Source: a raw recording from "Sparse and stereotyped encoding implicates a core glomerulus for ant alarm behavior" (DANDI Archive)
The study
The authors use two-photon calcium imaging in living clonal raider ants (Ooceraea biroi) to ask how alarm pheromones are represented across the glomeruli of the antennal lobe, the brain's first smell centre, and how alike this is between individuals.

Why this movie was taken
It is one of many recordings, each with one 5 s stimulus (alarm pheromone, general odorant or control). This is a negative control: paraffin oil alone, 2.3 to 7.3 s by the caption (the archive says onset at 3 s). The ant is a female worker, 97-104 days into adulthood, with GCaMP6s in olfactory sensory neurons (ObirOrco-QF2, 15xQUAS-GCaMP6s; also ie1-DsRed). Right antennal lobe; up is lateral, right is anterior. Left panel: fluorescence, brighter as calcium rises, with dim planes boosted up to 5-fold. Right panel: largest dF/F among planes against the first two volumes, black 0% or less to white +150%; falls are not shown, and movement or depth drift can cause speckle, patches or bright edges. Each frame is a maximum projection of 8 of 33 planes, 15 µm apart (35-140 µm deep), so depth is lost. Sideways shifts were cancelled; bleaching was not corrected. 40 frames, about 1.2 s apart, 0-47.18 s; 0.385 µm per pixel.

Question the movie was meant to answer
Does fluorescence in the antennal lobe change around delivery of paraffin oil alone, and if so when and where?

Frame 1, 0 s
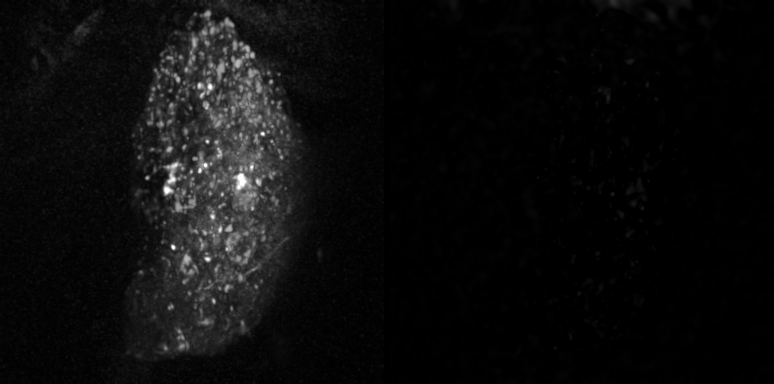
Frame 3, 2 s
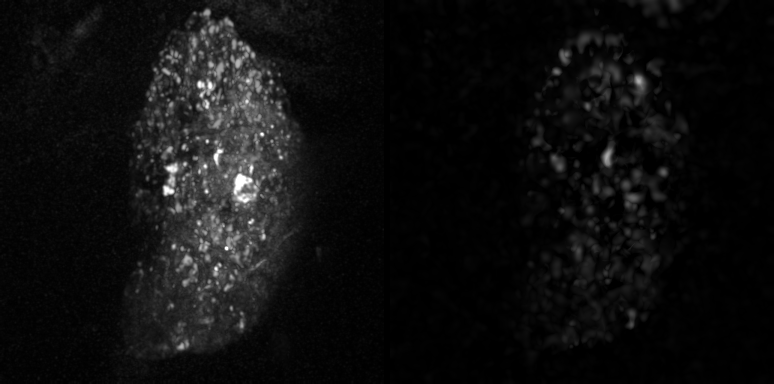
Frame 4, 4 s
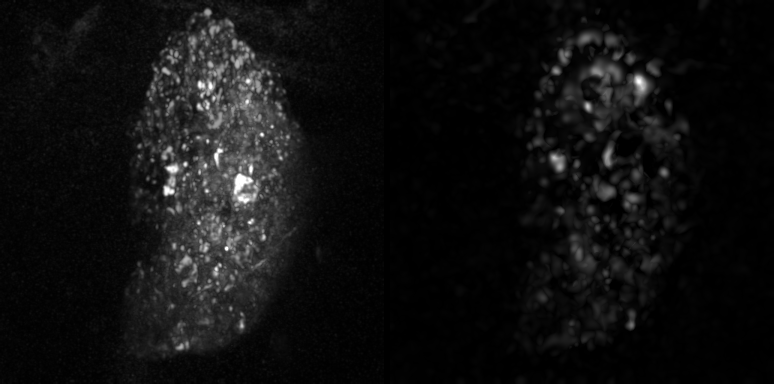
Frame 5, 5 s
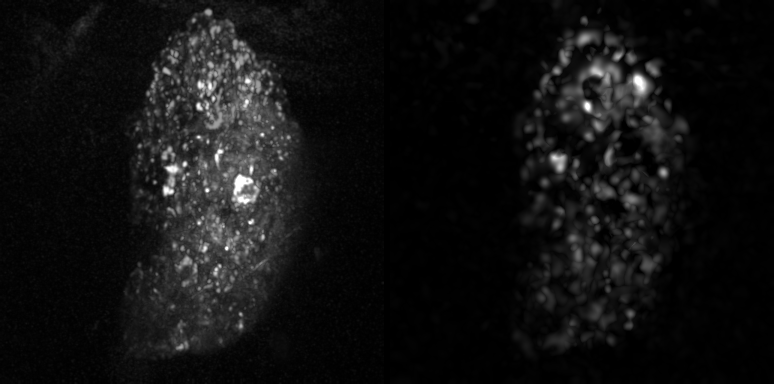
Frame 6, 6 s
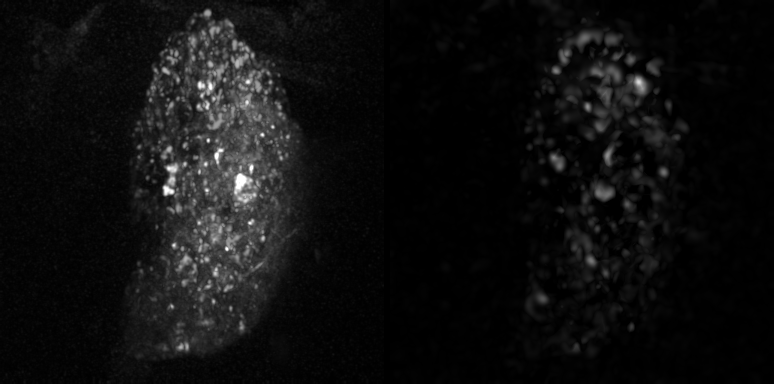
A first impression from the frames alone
A pheromone-sensitive site fades steadily through every change of depth in a no-odour trial. Seen: the clump is among the brightest objects at 0 s, clearly weaker by 22-28 s and hard to pick out by 47 s. The notes measured a loss of about half, against less than a tenth for the whole lobe. The fall continues through the near-baseline, displaced and 33 s layouts, so depth movement alone explains it poorly. Inference: calcium left from an earlier odour may be clearing very slowly from these sensory terminals, so the baseline would not be at rest and later dF/F there would be biased. The falls-hidden dF/F map cannot show this. Local bleaching or a very slow drift remain possible.

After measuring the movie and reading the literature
An odour-sensitive spot fades during a no-odour trial
In one ant given only odourless oil, one small smell-processing site that lights up after an alarm chemical began the recording bright and faded almost to background over about 40 seconds, so its 'resting' level was probably not at rest; why it started high is unknown.

Each glomerulus in the ant's antennal lobe gathers axons of smell neurons, and GCaMP reports their calcium. In this control one ant received only paraffin oil, yet one site at the posterior edge begins among the brightest objects and ends almost at background: net signal 0.195 to 0.025, -87%. This is seen, in 1 of 1 controls of this ant. It is not steady from the start; it holds for about 8 s, then declines.

What could not be tested comes first. The raw planes, the trial order and further controls of this ant were unavailable. The movie is a maximum projection of 8 planes 15 um apart, with dim planes boosted and a fixed contrast. Boosting and contrast are constant in time and clipping hides part of the fall, so they cannot create it. A glomerulus sliding between the displayed planes could, and its loss would have the same shape. The match between the shape lost here and the shape gained after 48% 6-methyl-5-hepten-2-one (r 0.89) therefore identifies the site, not the mechanism.

Three checks bear on drift. First, in matched layouts the clump keeps 0.33-0.44 of its contrast, while 57 bright objects keep a median 0.94; its three parts rank 1, 2 and 4 in loss. Second, with a stricter match the net signal falls from 0.153 to 0.059 between 13 s and 34 s at r 0.89, near the adjacent-frame ceiling of 0.93. Third, in the same ant's 48% trial the site rises from background to 0.100 at r 0.92 and later falls, so its brightness follows activity. Against this, slow layout components account for 95% of the control trace, and two other bright objects also lose half. I put a real calcium decline at about 78%.

Why it started high is untested. After-activity from an earlier odour is plausible: odour responses here fade over tens of seconds, also in another ant, and the ring glomerulus, which stays lit after these pheromones, is lit early in the control and dims somewhat. But the site plateaus before decaying, a 15 s decay needs a very recent stimulus, and the group's later Methods describe an initial paraffin trial with constant baseline. Its rises after stimulus offset in both pheromone trials leave room for spontaneous bouts or stray odour.

The nearest paper opened, PMC5960692, reports sensory-terminal calcium outlasting odour in flies. What is left as new is a single elevated, fading site in one control. Its practical point is narrow: at this site dF/F against the first two volumes would be biased, and a map that hides falls misses it.

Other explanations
1. Slow depth drift (about 16%). For: planes shown are 15 um apart, layout components explain 95% of the control trace, best high-pass matches (0.87-0.89) fall short of the adjacent-frame ceiling (0.93), and two other bright objects lose half at matched layout. Against: 57-object median retention 0.94; the clump's parts rank 1, 2 and 4 in loss; the same site switches on and off at near-ceiling layout match in the pheromone trials.
2. Photobleaching (about 2%). Against: other bright objects retain brightness; the site rises and falls within one trial.
3. Response to paraffin oil or air switch (about 4%). Against: bright at 0 s, before delivery.
4. Spontaneous bouts, self-released or lingering odour (about 25%, included above). For: late rises, about 8 s and 17 s, after the stimulus ended in both pheromone trials, so loosely tied to the valve. No unstimulated recording to test it.
5. Projection and display: see full report; cannot make a relative loss at one site with neighbours kept, unless with drift (rival 1).

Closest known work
Nearest opened: PMC5960692 (opened, passages): Drosophila sensory axon terminals show prolonged and off calcium responses that outlast the odour. Same: odour-specific after-activity in sensory terminals. Differs: fly, measured after its own 10 s stimulus; no later no-odour trial starting high.
PMC11265976 (opened, passages): same species and rig; 3-hexanone responses in PGb declined more slowly in old ants. Differs: follows a known odour.
PMC13733831 (opened, abstract only available): spontaneous calcium transients in sensory neurons of clonal raider ant pupae. Differs: pupae.
PMC10334690: source paper, could not be opened.
Left as new: one site in one adult ant's control trial starting elevated and fading.

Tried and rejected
Depth movement as sole cause: made less likely, not excluded. Layout regression was uninformative, since layout and time are confounded (R2 0.95 control, 0.79 and 0.48 pheromone trials). Shape match alone dropped as a test of mechanism. Bleaching and clipping. Trial order from sideways lobe position dropped: no direction in time. Patches in other ants' controls not counted. A check failed and was rerun as a check.

